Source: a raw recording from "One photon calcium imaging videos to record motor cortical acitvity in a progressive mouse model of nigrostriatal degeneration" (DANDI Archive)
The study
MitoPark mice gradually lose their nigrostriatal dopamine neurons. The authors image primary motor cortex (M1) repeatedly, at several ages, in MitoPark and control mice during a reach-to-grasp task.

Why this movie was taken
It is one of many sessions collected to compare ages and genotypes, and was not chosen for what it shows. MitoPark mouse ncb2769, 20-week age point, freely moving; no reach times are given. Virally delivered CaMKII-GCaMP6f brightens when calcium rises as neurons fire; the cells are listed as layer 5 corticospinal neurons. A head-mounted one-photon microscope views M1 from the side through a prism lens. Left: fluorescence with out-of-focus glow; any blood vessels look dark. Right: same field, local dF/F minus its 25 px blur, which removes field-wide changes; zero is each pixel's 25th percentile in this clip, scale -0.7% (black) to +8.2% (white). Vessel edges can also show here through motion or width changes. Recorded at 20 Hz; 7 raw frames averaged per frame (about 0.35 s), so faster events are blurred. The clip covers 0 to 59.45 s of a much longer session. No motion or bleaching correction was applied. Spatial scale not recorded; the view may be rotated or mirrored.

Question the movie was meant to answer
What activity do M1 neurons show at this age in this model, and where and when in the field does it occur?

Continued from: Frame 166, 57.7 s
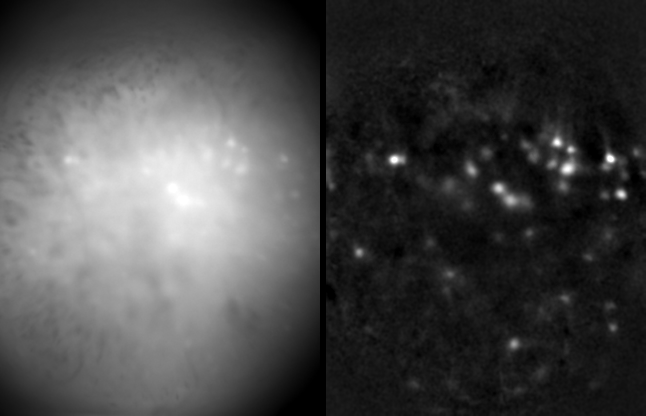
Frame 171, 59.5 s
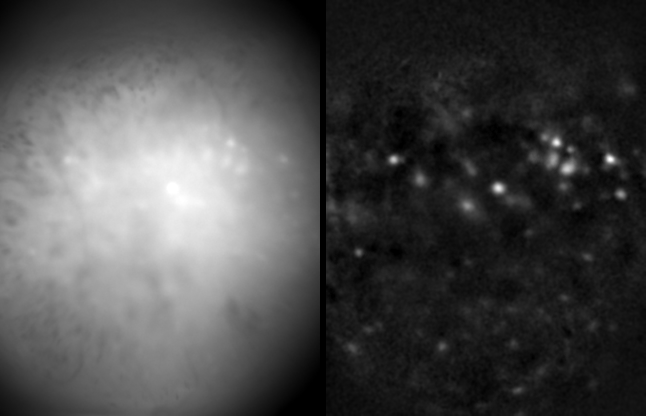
The widespread activity contracts as the clip ends, leaving sustained firing mainly in one central neuron and the persistent-flank ensemble with its edge cell. The central pair splits: the upper cell, which has been climbing for several seconds, stays bright to 59.5 s, while its lower neighbour fades from about 58.1 s, so the two share neither onset nor duration. The main opposite-flank neuron dims gradually, probably as its spiking tapers. Of the two deep neurons, one is fading by 58.1 s and the other only after about 58.1 s, fitting short bouts.

Recruitment continues singly. One cell between the opposite flank and the centre builds from 58.1 s to about 58.8–59.1 s, and another below it strengthens to 59.5 s. Within the ensemble, one member brightens as another weakens. Fixed cell positions with opposite trends favour local differences in drive over motion. Across this minute, M1 combines shifting active sets with occasional broader bouts, concentrated in the upper band; without behaviour or a control, neither can be attributed to reaching or dopamine loss.

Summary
Motor cortex pyramidal neurons integrate cortical and thalamic input. Their spikes admit calcium, which GCaMP6f reports and the cells then clear, so each signal follows recent firing with a lag. Even the quickest signals here took about 1 s to halve, so only longer plateaus point clearly to continued spiking. Over this minute, M1 did not fire as one unit: small sets of neurons took turns. One central neuron dominated at 0 s and then faded. Separate groups rose around 3.5–5 s, a lull followed at 8.4–9.1 s, and upper-band cells entered a stronger bout at about 15–18 s. From about 17.5 s a local ensemble toward one flank formed stepwise; its members stayed active or re-engaged through much of the remaining clip. A broad recruitment from 31.8 s became the clip's widest near 33.6 s, then gave way to stronger firing in fewer cells by 36.4 s. Further bouts began near 43–44 s and, after a second lull at 48.3 s, near 48.6 s. Cells usually started and stopped on their own schedules. By 59.5 s, activity had narrowed mainly to one central neuron and the flank ensemble.

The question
The movie answers this partly. It clearly shows sparse, shifting, cell-sized calcium activity, concentrated in a broad upper band with weaker, intermittent signals deeper. Scattered activity appears at 0 s, upper-band recruitment at 15.0 and 45.1 s, and the flank ensemble at 32.5 and 59.5 s. Uneven focus or expression could contribute to the band, and the local subtraction hides field-wide changes. With about 0.35 s averaging, spike timing and exact order are unresolved. Same-age clips from two control mice show the same sparse turnover with somewhat briefer events (median about 1.1–1.4 s at half height, against about 2 s here), but two other MitoPark mice also give 1.4 s, so expression or optics may explain the difference. Without reach times and matched animals, this movie cannot link activity to reaching, age or dopamine loss.

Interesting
1. Rises that look shared, such as the upper-band row at 44.1–44.8 s, are no more common than shuffled timing predicts: at most 8 of about 120 sites started within a second, while shuffling reached 10. Independent bouts could explain them. Common input remains possible, because a group of fewer than about 20 cells could escape this test. Confidence that the cells share input is low. Traces at 20 Hz across the whole session, aligned to video, and thalamic silencing would test it.

2. Members of the flank ensemble repeatedly re-engage, and some stay elevated for seconds. Most of its pairs were not co-active beyond chance here, so it may be a cluster of frequently active cells rather than a linked circuit. Confidence is moderate for recurrence of single cells, low for connectivity. Test co-activity against shuffled data across the session, then stimulate single members optogenetically.

3. Active somata appear well below the main band, while threads rise from or run beneath upper-band cells (the straight process at 32.5 s). The deep cells may include neurons outside layer 5, or the view may be oblique; the threads are probably apical dendrites. Confidence is low to moderate. Histology registered to the prism face, with retrograde spinal labelling, would identify the cells; two-photon imaging could trace the threads.

